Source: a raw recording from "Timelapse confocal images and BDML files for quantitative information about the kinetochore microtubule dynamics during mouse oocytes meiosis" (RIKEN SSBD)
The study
The authors ask how Aurora B/C kinase and PP2A-B56 phosphatase regulate the attachment of kinetochores to microtubules in mouse oocytes. The archive tags the set 'mitotic cell cycle', but the division filmed is meiosis.

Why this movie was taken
It is one of several oocytes in a series made to follow kinetochores and chromosomes in an experiment with the Aurora B/C inhibitor AZD1152. The archive labels every oocyte in the series as treated, but untreated controls may be included, so this oocyte's treatment is unconfirmed; dose and time of addition are unknown. Green is mEGFP-CENP-C (kinetochores), red is H2B-mCherry (chromosomes); microtubules are not labelled. Single merged view, a maximum projection of 17 planes 1 µm apart, so depth is lost. The 30 µm field (0.059 µm per pixel after 2x enlargement) covers the chromosome region, not the whole oocyte. 181 consecutive time points; interval and real times unknown. File order was reversed so that time runs forwards (inferred). Six segments are joined, without registration or bleaching correction. Sudden whole-field shifts are probably re-centring, and chromosomes can leave the imaged volume. Faint speckle is noise.

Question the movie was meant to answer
How do the positions and arrangement of kinetochores and chromosomes change over time in this oocyte during meiosis I?

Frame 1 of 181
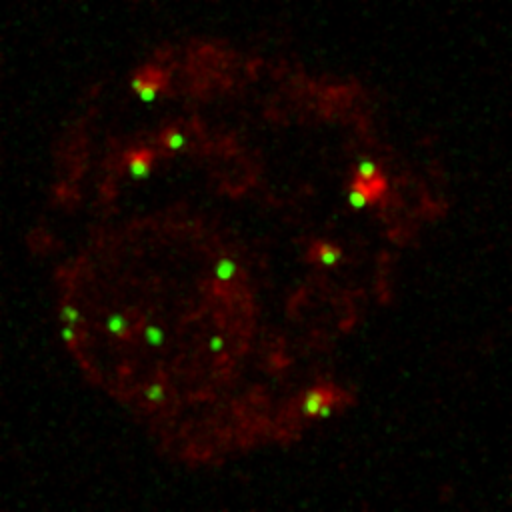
This is the nucleus (germinal vesicle) of a fully grown or nearly grown mouse oocyte, apparently still in prophase I, before nuclear envelope breakdown. H2B-marked chromatin is spread as a faint meshwork through a rounded territory about 24 µm across, with no compact chromosomes. Part of it rims a rounded, H2B-poor body, probably the nucleolus. A few dense patches elsewhere, probably pericentromeric heterochromatin, carry CENP-C spots at their edges, as expected for mouse chromosomes, whose centromeres lie near one end.

A mouse oocyte has 20 bivalents, homologous pairs held together by crossovers and cohesin, and each homologue's paired sister kinetochores normally act as one unit. That predicts 40 units, yet only about 16 spots are distinguishable. Centromeres probably cluster, and some may overlap in projection or lie outside the imaged depth. Roughly half sit on or near the nucleolus-like body, as expected when nuclear structures rather than a spindle position centromeres.

On meiotic resumption, chromosomes normally condense, the envelope breaks down, and an acentrosomal spindle captures the kinetochores, stretching bivalents between its poles. Aurora B/C destabilises microtubule attachments by phosphorylating kinetochore proteins; PP2A-B56 opposes it. The experiment asks how that balance sets attachment and alignment. Microtubules are unlabelled, so attachment must be inferred from kinetochore movement and bivalent stretch, and it is unconfirmed whether this oocyte received AZD1152.

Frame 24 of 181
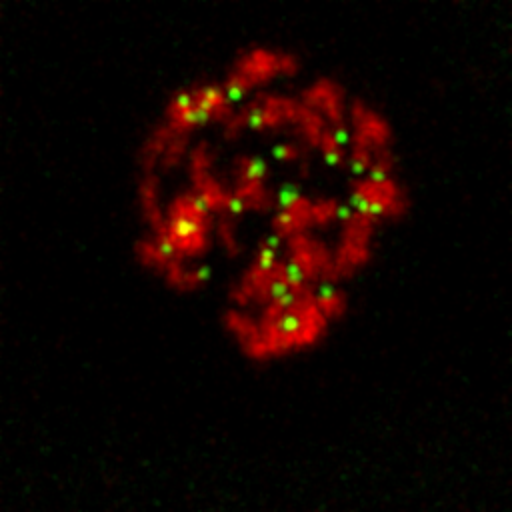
The oocyte has probably resumed meiosis: its chromosomes are condensing and gathering inward, most likely through germinal vesicle breakdown. CDK1 normally drives this by activating condensins and dismantling the lamina. Up to frame 13 the nucleus changes little. By frame 16 it is still about 25 µm wide, but CENP-C clusters are loosening into smaller, often paired spots, so centromeres begin separating before the territory contracts. It then shrinks quickly, to about 20–22 µm by frame 18, 18–20 µm by frame 20 and 15–18 µm by frame 24, with H2B now in thick, bright masses. The envelope is unlabelled, so its loss is inferred.

The nucleolus-like body goes at the same moment. Its chromatin rim brightens through frames 16–17 as a closed ring, then breaks between frames 17 and 18 into separate bright masses that still carry CENP-C clusters. This fits nucleolar disassembly at envelope breakdown, freeing the centromeres it had gathered. About 30 CENP-C spots are distinguishable by frame 24, nearer the expected 40. They form neither a belt nor a plate, giving no sign yet of spindle-driven alignment or bivalent stretch.

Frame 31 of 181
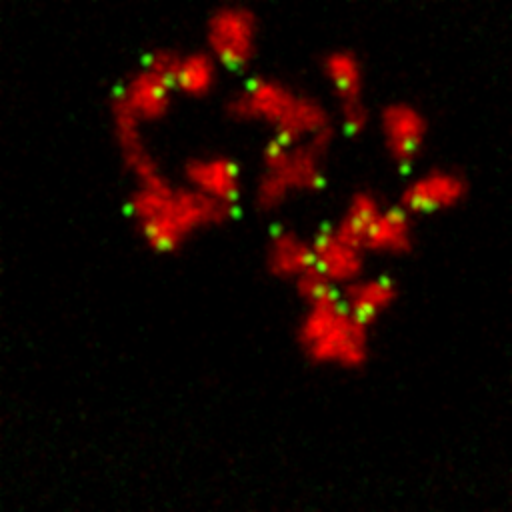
The oocyte is resolving its chromatin into individual bivalents and spreading them apart, an early prometaphase-like state. The contraction has reversed: from frame 25 the territory lengthens steadily in one direction, from about 18–19 to 22 µm by frame 31, while its shorter dimension stays near 16 µm. H2B masses become compact and gaps open between them, including in the interior. About 38 CENP-C spots are now distinguishable, supporting the expected 40 units with sister kinetochores acting together.

Many spots sit in pairs at chromatin edges. On several peripheral bivalents they face inward with arms outward, but those on one flank face out, so orientation is mixed. In other mouse oocytes, early microtubules push chromosomes toward the surface of a growing microtubule mass; that probably happens here, although lost nuclear confinement could contribute. One peripheral bivalent has spots about 2.5 µm apart, joined by thin chromatin, but most show no consistent stretch, so stable bipolar attachment is not evident. A thin strand still runs between two masses; it could be one drawn-out bivalent as easily as incomplete individualisation.

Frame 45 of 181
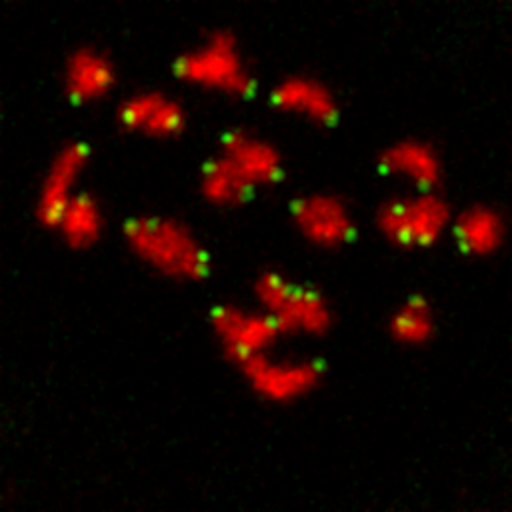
The oocyte is now pulling many homologous kinetochores apart, probably as spindle microtubules engage them, though without gathering the bivalents onto a plate. At frame 31 most paired CENP-C spots shared one side of their chromatin. Through frames 36–45 they move to opposite ends of compact or curved bivalents, about 2.5–4.5 µm apart in projection. Continued condensation could contribute, and lateral attachments could also produce such stretch, so it does not prove correct end-on biorientation.

Individualisation is largely complete, except in a crowded lower group, with about 38 spots still resolvable. The thin strand proves to be one stretched bivalent: a CENP-C spot caps its free tip by frame 33, and its length falls from roughly 6 to 4 µm, by recoil or tilting.

The territory widens from about 22 to 27 µm. Several bivalents lie along a similar axis, but others cross it or keep their spots close together, so alignment remains incomplete. Nothing yet indicates whether Aurora B/C is inhibited.

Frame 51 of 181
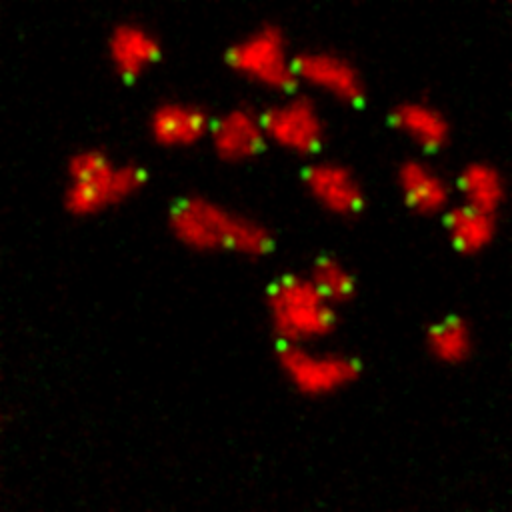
The oocyte is probably consolidating a common spindle axis while its bivalents remain dispersed. At least seven now lie roughly parallel, with homologous CENP-C spots at opposite ends. Most kept a similar span (about 2.5–4.5 µm) and changed orientation together by only some 10°. Such shared, sustained direction favours opposing microtubule forces over condensation alone, though without labelled microtubules it does not prove correct end-on attachment.

Their centres still spread over about 12 µm along that axis, so orientation is running ahead of congression. Two overlapping central bivalents slid apart into a row by frame 49, and the lowest bivalent separated from its crowded neighbour. Close to 40 spots can now be resolved, fitting 20 bivalents.

Some lag: two outlying bivalents keep both spots on one side of the chromatin, 1–2 µm apart, suggesting absent, one-sided or depth-tilted attachment. Such a mixture could occur with or without Aurora B/C inhibition.

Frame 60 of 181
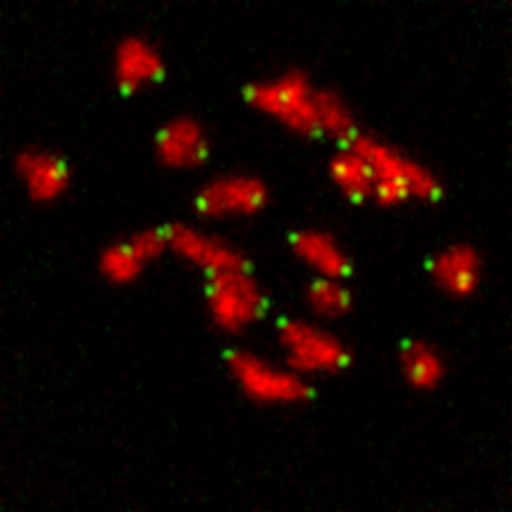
The oocyte keeps rearranging its bivalents without congressing them. Most still share the common axis, yet the whole set spans roughly 27–28 µm along it, much as at frame 51, and no plate forms. Relative to their neighbours, crowded bivalents at both flanks separate between frames 53 and 55. Others then slide past one another, and by frame 57 several along one edge lie nearly end to end. Gliding along shared microtubule bundles could explain these rows, but microtubules are unlabelled.

Kinetochore tension appears uneven. The lowest bivalent straightens as its CENP-C spots move from about 4.5 to 5.3 µm apart, consistent with stronger opposing pull. Another, formerly central, joins the crowded edge and its span falls from about 3.3 to 2 µm, through lost tension or tilting in depth. One outlier's paired spots have partly opened, but two at the opposite end still face inward with arms outward, so one-sided attachment is possible. This mixture still does not reveal Aurora B/C status.

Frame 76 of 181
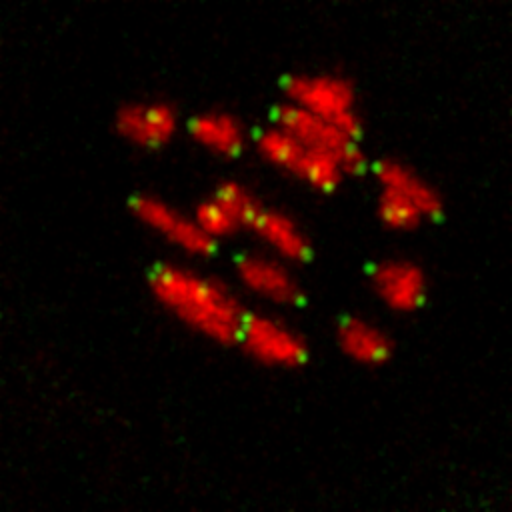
The oocyte is now starting to congress its bivalents, and most of those that lagged are acquiring opposing pull. The set stays about 28 µm long through frame 68, then narrows to about 25 µm by frame 72 and 21 µm by frame 76. About 38–40 CENP-C spots remain resolvable, so this is unlikely to reflect lost chromosomes.

One outlier is drawn in before it opens. With both CENP-C spots still facing inward, it moves roughly 3 µm relative to its nearest neighbour between frames 64 and 65 and merges with the crowded edge, so visible homologue stretch is not required for inward movement. At the far end, two bivalents that faced inward open between frames 68 and 71. By frame 76 their spots sit at opposite ends, about 3 and 3.6 µm apart, consistent with a second homologue gaining attachment to the other pole. One outlier on the first flank still has both spots on one side.

The end-to-end row along one flank largely gives way to side-by-side stacking by frame 76, while a chromosome-poor gap opens inside the set. Bivalents may be lining the surface of an unlabelled spindle. Centres still span roughly 18 µm along the axis, so there is no plate. Reorientation could be first capture or error correction, leaving Aurora B/C status unresolved.

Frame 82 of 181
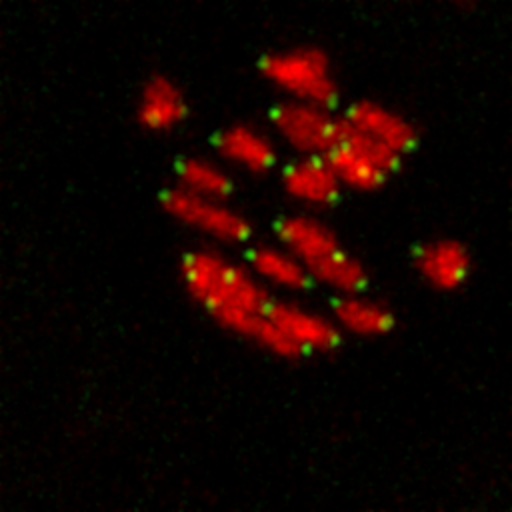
The oocyte gathers most of its bivalents while its two outliers first drift further out. Most now form a looser-than-plate band across the common axis, their centres within about 12 µm along it. Two far-flank bivalents shift inward, one relative to its neighbours by roughly 4 µm, and join a crowded group by frame 80. The lower far-end bivalent that opened earlier also moves in, keeping its CENP-C spots about 3 µm apart. Such movement with homologues held apart fits opposing microtubule pull, though attachments remain inferred.

Central bivalents that overlapped at frame 76 separate from frame 78 and are aligned by frame 80, by reorientation or tilting into view. The gap noted earlier no longer persists, weakening the idea that bivalents line a spindle surface.

The outliers set the full axial length, which grows from about 21 µm at frame 76 to 24 µm at frame 80 before easing to 22 µm. One has opposed spots yet stays displaced, so opening does not guarantee congression. The other still holds both spots inward, about 1.7 µm apart, possibly attached to one pole. Either could occur with or without Aurora B/C inhibition.

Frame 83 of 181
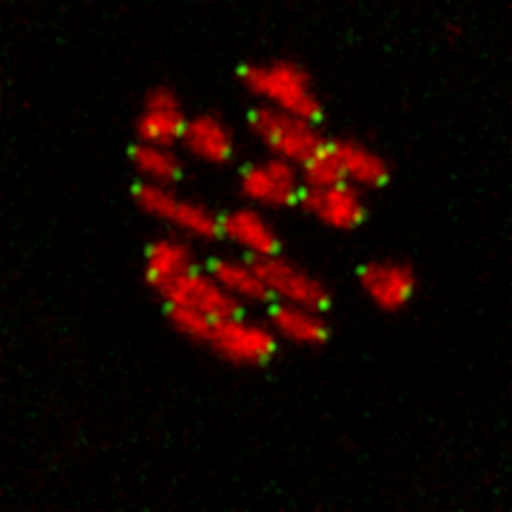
The oocyte draws in one of its two outlying bivalents without first opening it. Relative to the rest of the set, the bivalent with both CENP-C spots on one side moves roughly 2.4 µm inward and now abuts the band's edge. Its spots stay about 1.6 µm apart and still face the other chromosomes, so this second such entry also occurs without visible homologue stretch. It could be gliding along microtubules, or be pulled toward the far pole, with attachment still unproven.

This accounts for most of the shortening along the axis, from about 22 to 19 µm. The opposite outlier remains apart, its spots opposed.

Within the band, two overlapping central bivalents slide about 2 µm apart while each keeps its span, suggesting independent movement under sustained tension. Steps of similar size occur elsewhere in these stages, so such rapid rearrangement seems normal for this unsettled set. Aurora B/C status remains open.

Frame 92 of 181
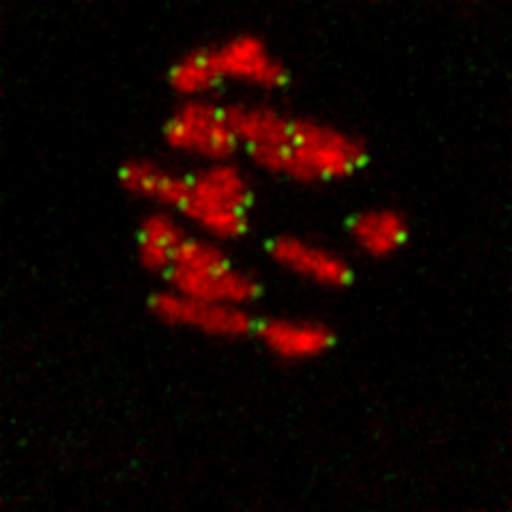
The oocyte keeps its bivalents bioriented-looking but mobile, and congression has stalled. Excluding the displaced far-flank bivalent, their centres still span about 11–12 µm along the axis. That outlier stays displaced with its CENP-C spots about 3 µm apart, so opposed pull alone is not centring it.

On the opposite side, a small bivalent leaves the band from frame 85, stands clear by frame 89, then returns by frame 91, a round trip of roughly 2–3 µm. Its spots stay at opposite ends throughout, as expected if the balance of poleward forces shifted without either homologue letting go.

The former one-sided bivalent overlaps a neighbour by frame 85. At frame 86 that pair shows two spots at each end, so it has probably opened, though its identity is less certain afterwards.

The lowest two bivalents slide end to end, one stretched to about 6 µm. A chromosome-poor gap reopens by frame 89, modestly reviving the spindle-surface idea. Aurora B/C status remains unresolved.

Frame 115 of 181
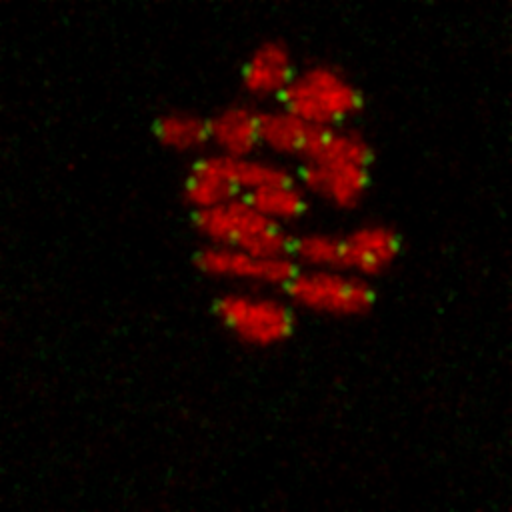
The oocyte now holds nearly all its bivalents under apparent opposing pull, and congression stays stalled until a late step inward. Through frames 103–111, CENP-C spots cap opposite ends of almost every resolvable bivalent, typically about 2.5–5 µm apart. No clearly one-sided bivalent remains, so biorientation is probably almost complete, although attachment itself is not visible.

The shared axis turns by roughly 10–15° by frames 103–107 and partly back by frame 114 while individual spans persist, suggesting spindle or whole-oocyte rocking.

Centring lags behind. Overall length along the axis holds near 17–18 µm through frame 111, then falls to about 15 µm by frame 115. The far-flank outlier stays apart through frame 114, then meets a neighbour at frame 115, moving inward about 2 µm or more without closing. On the opposite flank a small bivalent, probably the one that made the earlier round trip, leaves the band again from about frame 105 and still protrudes at frame 115. Centres still span about 11 µm: a thick band, not a tight plate. The interior gap has largely closed, so it was not a lasting feature. Aurora B/C status remains open.

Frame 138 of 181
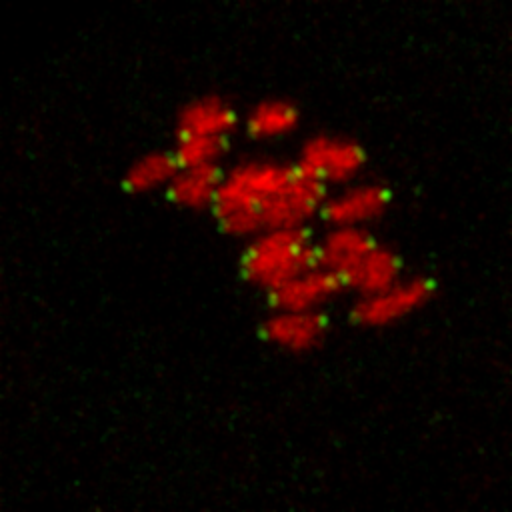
The oocyte keeps its bivalents under apparent opposing pull but centres them only in fits. From frames 115 to 119 the set lengthens along its axis from about 15 to 18 µm because single bivalents step out on both flanks. The small bivalent on one side drifts clear of the band through frames 118–121. On the other side a stretched bivalent protrudes, its CENP-C spots about 5 µm apart, while the long-displaced outlier beside it stays in contact with its neighbour and does not break away again. The two protruding bivalents are then drawn back, and overall length falls unevenly to about 13.5 µm at frame 129. It rebounds to about 17 µm at frame 131 as a bivalent protrudes again on the first flank, then stays near 14–16 µm, with bivalents protruding at both flanks at frame 138.

Resolvable homologues stay opposed, typically 2.5–5 µm apart, while their shared axis turns by roughly 25–30°, so the spindle or whole oocyte probably rotates. Excursions and returns without visible closing suggest changing force balance rather than wholesale detachment. Centres still span about 11 µm, often two bivalents deep, and no homologues have separated. Aurora B/C inhibition could leave such poor alignment, but so could slow congression in an untreated oocyte.

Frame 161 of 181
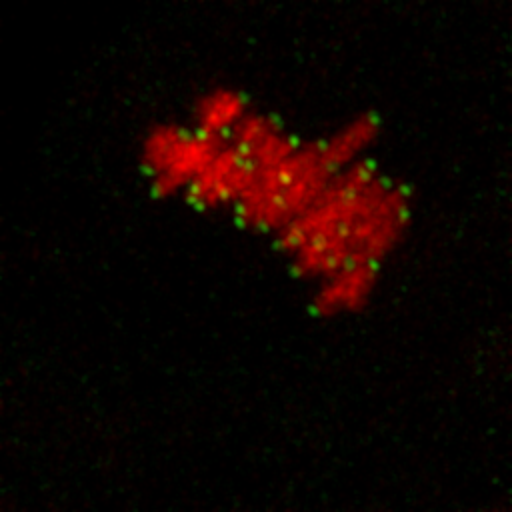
The oocyte is now bringing its bivalents close to a metaphase plate. Through frame 149 the set still measures about 14 µm along the spindle axis inferred from bivalent stretch, with two thin, stretched bivalents protruding on the same flank. The lower of these, which cannot be traced securely to any earlier outlier through the crowding, spans about 6 µm at frames 149–151 and is drawn in by frame 157. The upper one retracts only partly. By frame 161 total length is about 11–13 µm, most chromatin lies within about 9 µm, and gaps between bivalents close, although overlap in projection may exaggerate the packing.

Many CENP-C spots now line two opposite faces, suggesting balanced poleward pull. The shared axis turns by another 15–20°, and no homologues have separated. In other mouse oocytes, a CDK1–BubR1–PP2A pathway dephosphorylates the kinetochore protein HEC1 and stabilises attachments against Aurora B/C late in meiosis I (PMC7363986), which could explain such late alignment. Late congression makes a complete alignment block unlikely, but does not establish whether this oocyte received AZD1152.

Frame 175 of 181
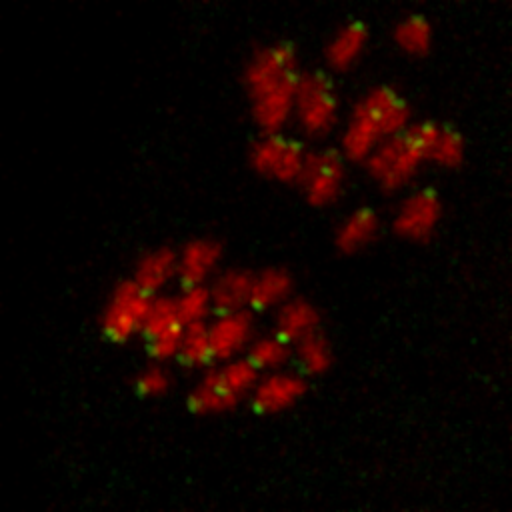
The oocyte has entered anaphase I, segregating its homologues between frames 173 and 175. Until then the bivalents hold a thick, shifting plate: gaps between neighbours reopen by frame 163, but the set does not disperse along the axis, with most chromatin within about 7–10 µm and some of the tightest packing at frames 165 and 171. At frame 173 one homologue-sized body already stands clear toward one pole with CENP-C at its leading tip, probably the first to separate. By frame 174 most chromatin has resolved into single homologues, although the two sets still overlap.

By frame 175 two chromosome groups lie about 14 µm apart, with no chromatin visibly bridging them. CENP-C spots mostly lead toward opposite poles with arms trailing, direct support for the predominantly bipolar, load-bearing attachments inferred earlier. In other mouse oocytes, APC/C destroys securin and cyclin B, freeing separase to cleave arm cohesin, while SGO2–PP2A protects centromeric cohesin so sisters travel together. Spindle elongation probably contributes to the separation.

Each group remains spread over roughly 11–14 µm along the axis, perhaps reflecting uneven starting positions. Overlap prevents confirming 20 chromosomes per side. The first meiotic division is known to tolerate rare misaligned bivalents (PMC3898714), so a thick plate need not block anaphase, with or without Aurora B/C inhibition.

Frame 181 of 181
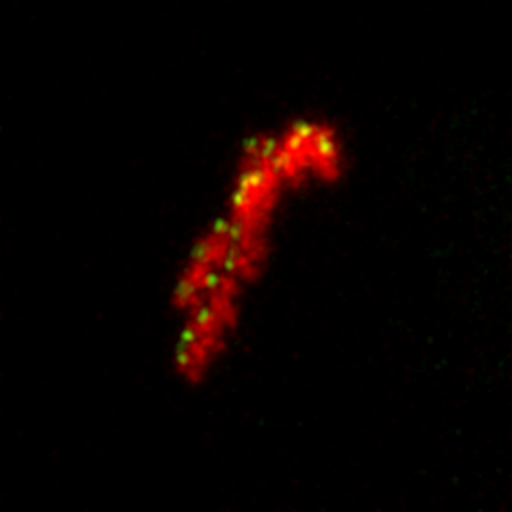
The oocyte completes the poleward phase of anaphase I, and the homologue set still in view packs into a thin late-anaphase plate. The chromosome-free gap between the sets widens from about 3 to 9 µm by frame 177, consistent with spindle elongation. The other set then leaves the imaged field, so its fate is unknown.

The remaining set stays about 10–12 µm deep along the spindle axis through frame 177, then flattens to roughly 8 µm at frame 179 and 3–4 µm by frame 181 as trailing chromosomes catch up. CENP-C still mostly leads, so kinetochore microtubules probably shorten toward a common pole. The plate meanwhile broadens from about 14 to 17 µm and curves, perhaps reflecting a wide acentrosomal pole.

About 18–20 CENP-C spots fit the expected 20, without proving correct segregation. No laggard remains visible in this set, so poor metaphase alignment did not prevent efficient segregation here. Polar body extrusion and Aurora B/C status remain unestablished.

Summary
A mouse oocyte in meiosis I must attach the homologues of its 20 bivalents to opposite spindle poles and then separate them. At frame 1 its chromatin is diffuse inside the nucleus, with CENP-C clustered at a nucleolus-like body and dense heterochromatin. That body breaks up at frames 17–18 as chromosomes condense and contract together (frames 16–24), probably through nuclear envelope breakdown; bivalents then individualise and spread during frames 25–31. Homologous kinetochores move to opposite ends of many bivalents by frame 45 and share an axis by frame 51, probably under microtubule pull.

Congression lags. The set narrows from about 28 to 21 µm during frames 68–76, the last clearly one-sided bivalent probably opens by about frame 86, and single bivalents keep leaving and rejoining the band on both flanks through frame 151. A thick plate forms by about frame 161 and persists until homologues separate between frames 173 and 175, with CENP-C mostly leading. The set still in view packs into a thin plate by frame 181. Real times are unknown.

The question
Partly answered. Kinetochores go from clusters (frame 1) to paired spots on one side of most bivalents (frame 31), then to opposite ends along a common axis (frames 45–51). Bivalents spread over about 27–28 µm (frames 51–68), gather into a loose band (frames 76–82), and rearrange until a thick plate forms (about frames 161–172), most of its chromatin within 7–10 µm along the axis. The shared axis also turns (frames 92–161). Homologues separate by frame 175, leaving one compact set in view at frame 181.

This arrangement sequence is clear, but projection hides depth, individual bivalents cannot always be followed, and the other set leaves the field. Attachment is inferred. Two other oocytes filed under the same label behave differently: one or more bivalents stay stranded and the chromatin pulls out into masses still joined to each other. This oocyte gathers every bivalent and separates its sets cleanly, which fits intact or only mildly disturbed Aurora B/C activity, but its treatment, and theirs, is unconfirmed.

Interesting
1. Homologue stretch precedes centring. Bivalents align by frame 51, yet a far-flank outlier remains displaced with opposed CENP-C spots through frames 82–114. Centring may need force balancing beyond opposing pull. I am fairly sure of the lag, less of the cause. Labelling microtubules, testing cold-stable attachments and perturbing the chromokinesin Kid could test this.

2. Two bivalents appear to move inward with both spots still on one side: about 3 µm between frames 64 and 65, and about 2.4 µm at frame 83. They may glide along microtubules before biorienting. Confidence is moderate for the movement, low for the mechanism, given two single-step events seen in projection. Faster three-dimensional imaging with labelled microtubules, with and without CENP-E inhibition, could test this.

3. Anaphase starts from a thick plate, with bivalents still protruding at frames 169–172. The checkpoint may be satisfied by attachment rather than alignment; the first meiotic division is known to tolerate rare misaligned bivalents (PMC3898714). I am confident about the thick plate, moderately about this explanation. Imaging MAD2 and securin in confirmed control and AZD1152-treated oocytes, then counting chromosomes in the resulting eggs, could test it and reveal segregation errors.

